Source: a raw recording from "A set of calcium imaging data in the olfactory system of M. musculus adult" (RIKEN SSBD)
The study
In vivo two-photon GCaMP imaging of sensory neuron cell bodies, their axon terminals in olfactory bulb glomeruli, and mitral/tufted cell dendrites and cell bodies. The collection was made to compare activity during nasal airflow (natural breathing, artificial sniffing or continuous flow) and during odors at several dilutions.

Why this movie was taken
It is one odor trial, hexylaldehyde at 1:100 (dilution inferred from the file name), in a living, tracheotomized adult mouse. GCaMP3 reports calcium in mitral/tufted cells (dendrites in glomeruli, inferred). Artificial sniffing is inferred at one cycle per 0.6 s. Both panels show the same 509 x 509 µm field, 1.99 µm per pixel. Left: lightly smoothed gray fluorescence, fixed contrast. Right: dF/F against the 48-53 s mean, blurred by 4 µm: black no change, red +30%, yellow +80%, white +150% or more, blue -25%, cyan -50%. 88 frames, 0.429 s apart, 3-frame running mean, cover 39.9-77.3 s of 81 s. Stimulus times were not recorded; onset near 55 s is inferred from sampled trials of the series, offset is unknown. No motion or bleaching correction; detector offset not subtracted. Single sniffs are not resolved; fast flicker or banding may be aliasing.

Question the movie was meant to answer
Does mitral/tufted fluorescence change around odor delivery, and if so where, when, in which direction and for how long?

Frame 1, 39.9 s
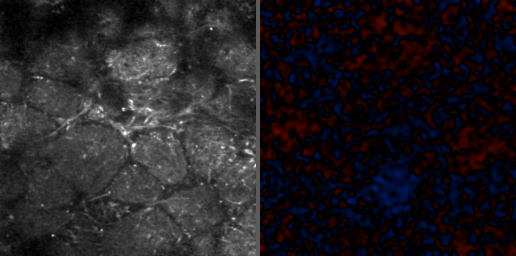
The mitral and tufted cells, the olfactory bulb's output neurons, are being filmed at their input stage. Their apical dendrites branch into glomeruli, seen here as tightly packed rounded or polygonal territories outlined by dark borders, with bright processes running between them. From other work, each glomerulus collects axons from sensory neurons expressing one odorant receptor. These axons release glutamate onto the tufts, while local interneurons inhibit both the axon terminals and the output cells. Calcium can therefore rise where hexylaldehyde recruits matching receptors and fall where inhibition or loss of input lowers ongoing firing. Airflow alone can also drive sensory neurons, partly through their mechanical sensitivity; earlier studies, as reviewed recently, found airflow responses in about half of glomeruli [PMC13116878]. Artificial sniffing therefore probably sustains some activity before odor arrives.

The network is in this pre-odor state now, well before the inferred onset near 55 s. GCaMP3 outlines the tufts at resting brightness, and most change is weak, fine-grained noise. Yet the small glomerulus just below the polygonal one at the dendrite junction is about 5% below its 48-53 s level, and the speckled glomerulus on the other side of the polygonal one is about 4% above its own. Because these patches roughly fit whole glomeruli, they probably reflect glomerulus-specific spontaneous or airflow-driven activity. One frame cannot tell a slow drift from a flicker, and slight focus shift could contribute.

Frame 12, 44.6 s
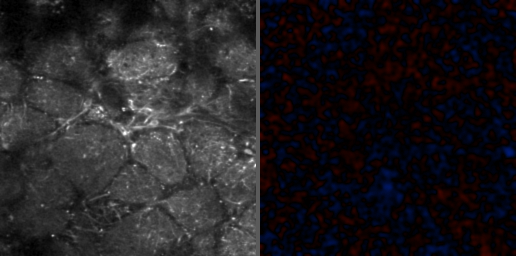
The output-neuron network stays in its pre-odor state, with no sustained rise or fall in any glomerulus. The small glomerulus just below the polygonal one loses its dip within half a second, is 2-3% above its reference by 40.8-41.2 s, dips again near 42.5-43.3 s and once more at 44.6 s. The speckled glomerulus does nearly the reverse, from about 4% above its 48-53 s level to 3% below, then 2-3% above at 42.9 s and weakly below again at 43.8 s.

Because the fluctuations follow glomerular territories and the two glomeruli tend to move in opposite directions, they probably reflect calcium that rises and falls across tufts sharing the same sensory input, rather than tissue movement. Artificial sniffing could drive this, with each glomerulus peaking at its own phase of the airflow cycle. Sampling is too sparse to follow single sniffs, so the apparent rhythm may be aliased. An odor response should outlast and exceed this flicker.

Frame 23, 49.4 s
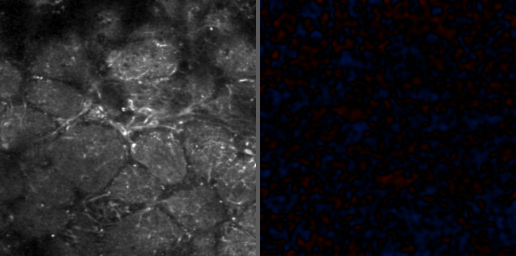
The output neurons remain in their pre-odor state: no glomerulus holds a rise or fall, and the tufts keep their resting GCaMP3 brightness. The small glomerulus just below the polygonal one stays 2-3% low until about 46.3 s, loses most of that dip, and is about 1% above its reference level by 49.4 s. The speckled glomerulus rises 2-3% near 47.2-47.6 s and dips briefly at 48.5 s. Neither change outlasts the flicker, so neither looks like recruitment of the network.

The two glomeruli still deviate at different moments and often in opposite directions, which fits tufts following separate receptor-specific inputs under sniffing, although single swings are close to noise. A compact bright structure at the field's edge swings between low and high, perhaps from slight tissue movement. The calmer map at 49.4 s is not evidence of quieter neurons, because these frames now fall within the reference window itself. The network thus provides a stable baseline for judging the odor response.

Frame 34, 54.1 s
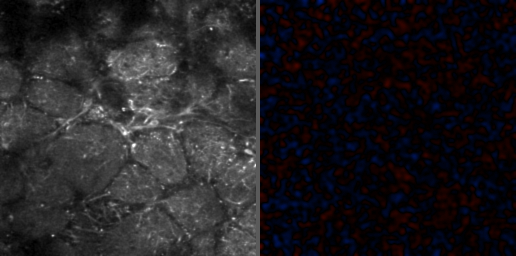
The mitral and tufted cells are still at rest just before the inferred odor onset, and no glomerulus holds a rise or fall. The small glomerulus just below the polygonal one falls about 2% below its reference level at 50.2 s, is above it at 51.1 s, below at 52.4 s and weakly above again at 54.1 s. Taken over all the pre-odor seconds, it and the speckled glomerulus carry a ripple of about 1.5 s in opposite phase, and a similar ripple fills a territory at the field's edge. The large round glomerulus lacks it.

A 0.6 s sniff sampled every 0.43 s would appear as just such a false rhythm, so airflow-driven calcium in particular tufts probably produces it. Averaging three frames leaves only about a fifth of such a ripple, so the true swing is probably near 5%, not the 1% displayed. Confinement to certain glomeruli and opposite phases argue against tissue movement. From other work, airflow responses vary strongly between glomeruli [PMC13116878].

By 54.1 s the frames lie beyond the reference window, yet the tufts remain near baseline, which is better evidence of stability than the calm map at 49.4 s. A rise of about 1% in one glomerulus toward the field's edge is no larger than earlier flicker. If odor has already arrived, its effect on the output cells is not yet visible.

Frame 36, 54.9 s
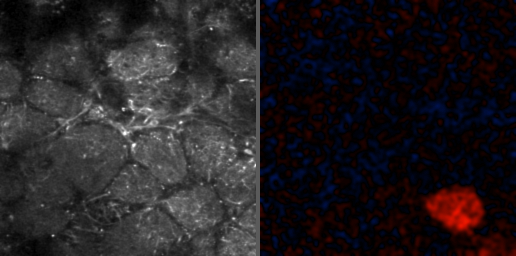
The output network now begins what is probably its odor response, with one glomerulus recruited first. GCaMP3 in its mitral/tufted tufts jumps from within baseline flicker at 54.5 s to about 20% above reference at 54.9 s, and the glomerulus also brightens in raw fluorescence. The three-frame average spreads the onset, so the true rise could be steeper and start up to one frame later.

The rise fills the glomerulus and stops at its border, as expected if many tufts share glutamate from sensory axons carrying one hexylaldehyde-sensitive receptor. Coupling among sister tufts and excitation by external tufted cells probably help spread it within the glomerulus. Tissue movement would not brighten one whole territory so selectively.

A neighbor at the corner of the field rises more weakly, by about 6%, perhaps through a less sensitive receptor or a later start. The glomeruli bordering the leader on two other sides remain flat, wherever they fall in the scan, so its lead is not a product of scan order. Other glomeruli stay near baseline, without clear suppression. The faint rise at 54.1 s was in this leading glomerulus, but it did not grow steadily, so it is not a convincing onset.

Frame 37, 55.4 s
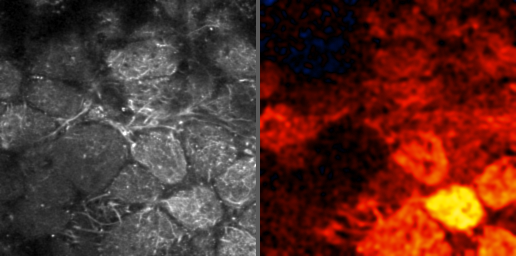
The odor response now spreads from one glomerulus to a graded group of output channels. The leading glomerulus climbs from about 20% to about 80% above reference, while the corner neighbor, the polygonal glomerulus, the one at the field's edge and the large one beside the leader reach roughly 35-45%. At this odor strength, hexylaldehyde probably activates several receptors, each exciting its own set of tufts, with affinity and axon number setting drive. The leader's head start fits higher sensitivity; scan order cannot produce it, because glomeruli on either side of it were still flat a frame earlier.

The polygonal glomerulus fills unevenly, perhaps because its tufts are not equally active. Nearby dendritic strands also brighten, fitting calcium entry as output cells fire. A weaker rise covers much of the rest, partly perhaps out-of-focus light from other responding processes. The large round glomerulus beside the dendrite junction stays near baseline, arguing against a uniform brightness artifact. No clear suppression appears.

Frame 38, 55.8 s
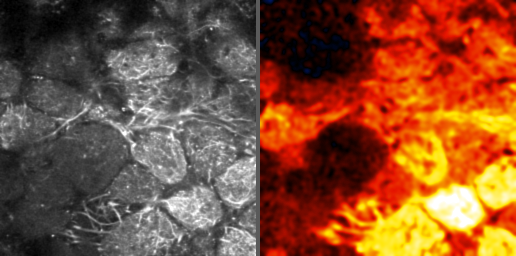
The odor response deepens across the output network, with the same glomerulus in the lead. The leading glomerulus climbs from about 80% to about 140% above reference, near the display limit, while the corner, edge and large neighbors reach about 85-100%. The polygonal glomerulus still fills unevenly, with some of its tuft strands well ahead of others (about 50-80%), so calcium differs between processes sharing one glomerulus.

Dendritic shafts now join strongly: the bundle running from the junction toward the field's edge goes from about 30% to 80% and overtakes the polygonal glomerulus. This exceeds most adjacent tissue, so stray light from other glomeruli is an unlikely main cause. Output cells are probably firing, with spikes opening calcium channels along their apical dendrites, as known from other work.

The large round glomerulus gains only about 7% and keeps sharp borders, presumably because its receptor responds poorly or inhibition offsets its drive. Part of even this small rise may be stray light. No clear suppression appears.

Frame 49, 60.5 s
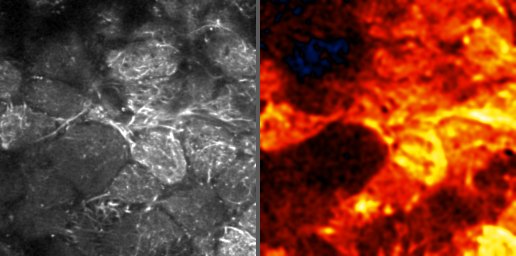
The output network passes its overall peak and splits into transient and sustained channels. Near 56.7 s the leading glomerulus and its large and edge neighbors reach or approach the 150% display limit. The leader and edge glomerulus then collapse to about 15-25% by 58.8 s, and the large neighbor follows about a second later, near 15% by 60.5 s. The corner glomerulus relaxes only from about 120% to 87% and the polygonal one from 105% to about 70%, while the dendritic bundle stays near 100%.

The odor ending would not easily explain such selective loss. The strongest drive probably shuts itself down, either because sensory neurons adapt or enter depolarization block, or because glomerular interneurons inhibit axon terminals and tufts. In another mouse study, raising odor concentration turned the glutamate input of some glomeruli from steady to strongly adapting while neighbors kept responding [PMC8059884], which favors a presynaptic cause. GCaMP3's own slow decay means firing may have stopped sooner than fluorescence shows. The earlier ranking therefore described onset strength, not persistence.

A dim glomerulus on the side away from the leader never joins and ends about 2% below reference. This could be lateral inhibition, but so small a dip cannot yet be told from focus drift.

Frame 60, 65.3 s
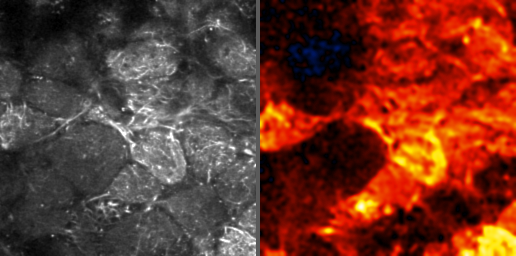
The sustained output channels now separate further: some tufts hold their calcium while the dendritic bundle gradually loses it. GCaMP3 in the bundle running toward the field's edge drops from about 105% to 50% over reference between 60.5 and 65.3 s, and the processes beside the polygonal glomerulus fade more modestly. The polygonal glomerulus eases only from about 70% to 60% with the same uneven strands, and the corner glomerulus from 87% to 79%, so bleaching or a shared focus shift cannot easily explain the bundle's decline.

The leader's signal fell by four fifths in little over a second, so GCaMP3 clears quickly here and the plateaus probably need continuing sensory input or recurrent excitation. The bundle's faster fall suggests firing is waning in its own cells, perhaps through adaptation or inhibition; these cells probably serve glomeruli other than the polygonal one.

The leader and its large neighbor do not recover. The dim glomerulus stays only about 2% low, but the faint 1.5 s airflow ripple it carried before odor is now nearly gone, while the polygonal glomerulus ripples strongly. The dim tufts have therefore probably lost airflow-driven activity, which supports suppression better than the small dip does. A compact bright structure at the field's edge brightens steadily from about 61 s, either a slowly responding process or one shifting into view.

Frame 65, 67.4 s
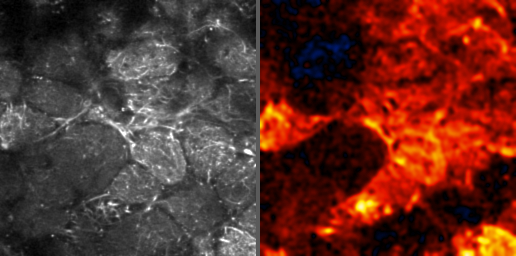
The sustained channels now begin to shut down together. The polygonal tufts hold near 60% above reference through 66.6 s, ease at 67.0 s, and fall to about 40% by 67.4 s, both in the bright strands and between them. The corner glomerulus drops in the same moment, from about 75% to 57%, as do the small glomerulus below the polygonal one, the territory at the field's edge above the corner one (35% to 18%) and the bright glomerulus beyond the dendrite junction. That speed fits GCaMP3 decay after a sudden loss of drive.

So many glomeruli with different receptors falling at once most simply marks odor removal near 67 s, with sensory axons releasing less glutamate; a network-wide rise in inhibition is also possible. The glomerulus at the opposite edge has barely begun to fall, and the bright processes below the polygonal one stay near 80%, so some tufts remain active longer. Their stability argues against a general loss of focus.

The dim glomerulus stays slightly low. Small below-reference patches appear within the former leading glomerulus, between the polygonal and corner ones, too faint to call suppression.

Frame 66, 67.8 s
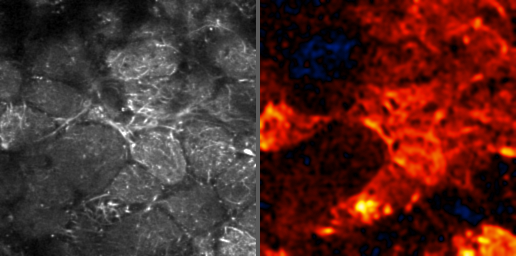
The shutdown continues and widens across the output network, supporting a shared loss of drive rather than a change in the polygonal glomerulus alone. Its tufts ease further, from about 40% to 30% above reference, with the same strands still ahead. The speckled glomerulus beside it falls more completely, from about 30% to 15%, leaving only a few processes raised. The corner glomerulus drops from 57% to about 42%, its edge neighbor nearly reaches baseline, and the glomerulus at the opposite edge now follows, from about 40% to 30%. Less glutamate from sensory axons as odor clears would fit, with GCaMP3 decay and frame averaging smoothing the fall; rising inhibition could also contribute.

Only the bright processes below the polygonal glomerulus and the dendritic tangle above the junction change little, so their cells probably still receive input or sustain recurrent excitation. In the former leading glomerulus, the below-reference patch becomes larger and more continuous. It could reflect inhibition or afterhyperpolarization following the early strong response there, but remains shallow, and fading stray light from neighbors could help unmask it.

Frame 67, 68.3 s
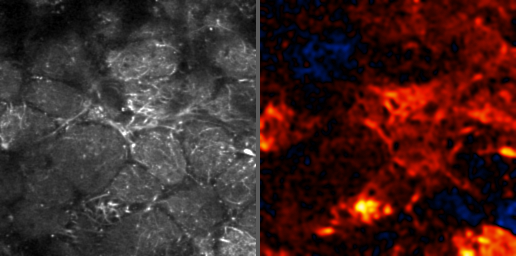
The output network keeps shutting down, and the polygonal glomerulus loses most of what remained of its response. Its tufts fall from about 30% to 16% above reference, with the strands that had led now barely ahead of the rest. Having dropped from near 60% in less than two seconds, they fit GCaMP3 clearing after drive stops abruptly.

The dendritic tangle above the junction holds near 33% and now exceeds the polygonal glomerulus, supporting the idea that many of these processes serve other glomeruli. The bright processes below the polygonal glomerulus also hold. The corner glomerulus keeps falling but more slowly, from about 42% to 36%, so release from the odor is not uniform; its receptor may keep responding to lingering traces.

Below-reference signal spreads through the former leading glomerulus and part of the speckled one, and is clearest in the territory at the field's edge above the corner glomerulus, which has gone from about 35% above to 8% below in just over a second. Calcium here probably undershoots because inhibition, afterhyperpolarization or adapted sensory neurons reduce ongoing airflow-driven activity; this edge territory showed an airflow ripple before odor. Raised neighbors argue against general focus loss, though a local shift remains possible.

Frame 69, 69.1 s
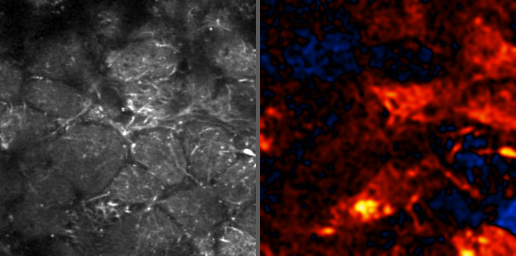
The output network now moves in opposite directions: most odor channels finish shutting down while two glomeruli gain calcium again. The polygonal tufts fall from about 16% above reference to 7% by 69.1 s, the glomerulus at the opposite edge fades to a few raised patches, and the corner glomerulus slips from 36% to 27%. Below-reference signal deepens to about 14% in the edge territory beside the corner glomerulus, spreads through the speckled one and appears weakly in the one above the dendritic tangle, fitting inhibition, afterhyperpolarization or lost airflow drive after odor ends.

Meanwhile, GCaMP3 turns upward in two glomeruli that had just fallen with the rest: the one beyond the tangle near the field's edge, from about 16% to 23%, and the small one below the polygonal glomerulus, from 8% to 13%. These tufts may be rebounding as odor-evoked inhibition lifts, or receiving late sensory input as odor thins. A shared loss of drive accounts for the fall but not for these reversals. The tangle and bright lower processes hold, so uniform focus loss is unlikely, though local shifts remain possible.

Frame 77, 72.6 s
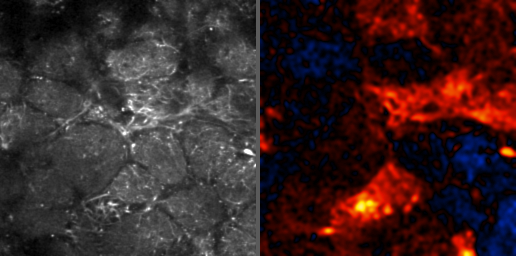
The output network continues to reorganize after the early response, with late-active glomeruli taking over from the last sustained one in the corner. The corner tufts, falling since about 67.4 s, reach 19% at 69.6 s and 4% by 70.4 s, then pass below reference to about -6% by 72.6 s; a bright neighboring patch stays raised. This channel therefore began its fall with the others but took about 1.5 s longer to clear than the polygonal glomerulus, as lingering odor at a sensitive receptor could explain. The polygonal tufts settle at reference, and suppression in the speckled glomerulus broadens to about 7% as its last raised strands fade.

The two glomeruli that turned upward at 69.1 s behave differently. The one beyond the tangle falls back from about 23% to 13% by 70.9 s and 8% by 72.6 s, whereas the small one below the polygonal glomerulus fills to its borders and stays near 20%. Calcium also climbs beside the tangle, toward the field's edge, from about 12% at 69.1 s to nearly 40%, in a territory that had responded strongly but briefly at odor onset. Release from inhibition as stronger channels fall silent could explain these staggered gains, as could sensory neurons recovering while odor thins; a local focus shift could contribute.

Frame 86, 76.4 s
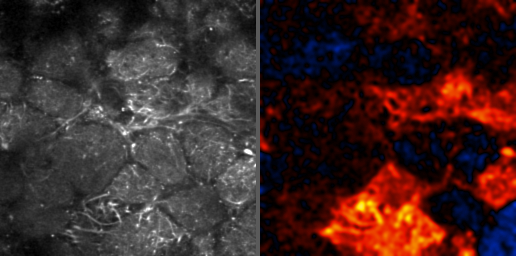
The output network reactivates two glomeruli, about 20 seconds after the inferred odor onset and 6-8 seconds after the shared shutdown. GCaMP3 in the large glomerulus beneath the small late riser climbs slowly from near baseline at 72.6 s to about 40% above reference, its brightest tuft strands reaching about 70% and emerging in raw fluorescence. A second glomerulus, at the field's edge between the speckled and corner ones, stays near baseline until about 73.9 s, then reaches about 25% and brightens in raw signal too. Both fill to their borders while glomeruli between them stay below reference, so a general focus shift is unlikely.

These are the same large and edge glomeruli that peaked at onset and collapsed within seconds, so their tufts were silenced, not lost. The other odor channels had fallen silent several seconds earlier, which weakens my idea that stronger channels going quiet release these late ones. Sensory neurons recovering from adaptation or depolarization block as odor concentration falls could better explain staggered starts, though slower disinhibition or rebound excitation remains possible. The former leader, silenced in the same way, does not return. The tangle beyond the junction fades by about a third, so its cells probably still receive some drive.

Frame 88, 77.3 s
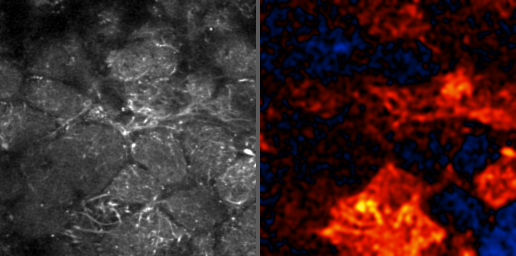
The output network holds its late pattern rather than recruiting or releasing another glomerulus. The large late riser stays near 35-40% above reference with the same strands ahead, and the one at the field's edge stays near 25%. With GCaMP3 clearing in about a second, these plateaus probably need continuing glutamate input or recurrent excitation.

The corner glomerulus, once a strong sustained channel, stays about 10% below reference, as does its neighbor at the field's edge. Dips of only 3-4% persist in the speckled glomerulus and in the former leader. In the corner pair the airflow ripple seen before odor has also shrunk to less than half, so their tufts have probably lost airflow-driven input or are still inhibited, though uncorrected bleaching or slow drift may contribute. The tangle fades slightly, little beyond flicker.

Across this trial, output cells show early transient, sustained and late rises, plus lasting dips, each mostly confined to glomerular borders, and some glomeruli respond both early and late. Late channels remain active at the last frame, so their duration is unknown, and without a blank trial the movie alone cannot prove that odor caused them.

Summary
Mitral and tufted cells extend apical tufts into glomeruli, each collecting sensory axons that carry one receptor (known from other work). Tuft calcium therefore reports receptor-specific excitation, shaped by local inhibition. Until about 54.5 s, GCaMP3 only flickered around its resting level, partly as a 1.5 s ripple in certain glomeruli that probably is the 0.6 s sniff seen through sparse sampling. At 54.9 s one glomerulus rose about 20%. By 55.4-55.8 s a graded group of glomeruli and dendritic bundles had joined, and the strongest reached about 140% or more at 56.7 s. The leader and edge glomerulus collapsed by 58.8 s and the leader's large neighbor by 60.5 s, while others held. From 67.0 s the remaining channels fell together: the polygonal glomerulus was nearly at baseline by 69.1 s, the corner one more slowly, by about 70.4 s. From 69 s some tufts rose again, including the large and edge glomeruli after 72.6 s, still active at 77.3 s.

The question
The movie answers largely yes. Mitral/tufted fluorescence changes clearly near the inferred odor onset. It first rises in one glomerulus (54.9 s), then in many glomeruli and dendrites (55.4-56.7 s). Rises last about 3.5-5.5 s in transient channels and about 13 s in sustained ones (65.3 s shows the latter); late rises outlast the movie. The synchronous fall near 67-68 s probably marks odor removal, about 12 s after onset. Two other trials of the same odor and field repeat the sequence, with half-falls within about half a second; one starts its late rises about 2 s later. The pattern is therefore reproducible rather than spontaneous. The large round glomerulus beside the junction rises only about 11%. A dim glomerulus sits just 2-4% low after 60 s; at 77.3 s the corner glomerulus and its edge neighbor are about 10% below reference and the leader about 3%. Rises are convincing; dips are less certain because bleaching and focus drift were uncorrected. Without recorded stimulus times or a blank trial, odor causation and true off responses remain inferred.

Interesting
1. The large and edge glomeruli that collapse early are the ones that return late (58.8 and 76.4 s). Their sensory neurons or tufts may escape depolarization block, adaptation or inhibition as odor thins. The match is firm and repeats across trials; the mechanism is not known, though strongly adapting glutamate input at high concentration has been seen elsewhere [PMC8059884]. Test: record odor timing, vary concentration, and image sensory terminals in the same glomeruli.

2. Some glomeruli carry an airflow-like ripple before odor, two of them in opposite phase (39.9-54.1 s). The ripple shrinks in the dim glomerulus during odor and in the corner pair after it, where the dips lie. Odor may thus silence airflow-driven activity. The ripple is clear in three trials; its link to the dips is moderate. Test: image faster, stop airflow, run blank trials, and block GABA receptors locally.

3. Strands within the polygonal glomerulus differ in brightness during its plateau (65.3 s), in a pattern that is stable over seconds and repeats in another trial, so sister tufts may not respond equally. Sister cells of one identified glomerulus are known to fire differently to most ligands [PMC5890244]. Uneven focus could mimic this; confidence is moderate. Test: sparse labeling with faster volumetric imaging.

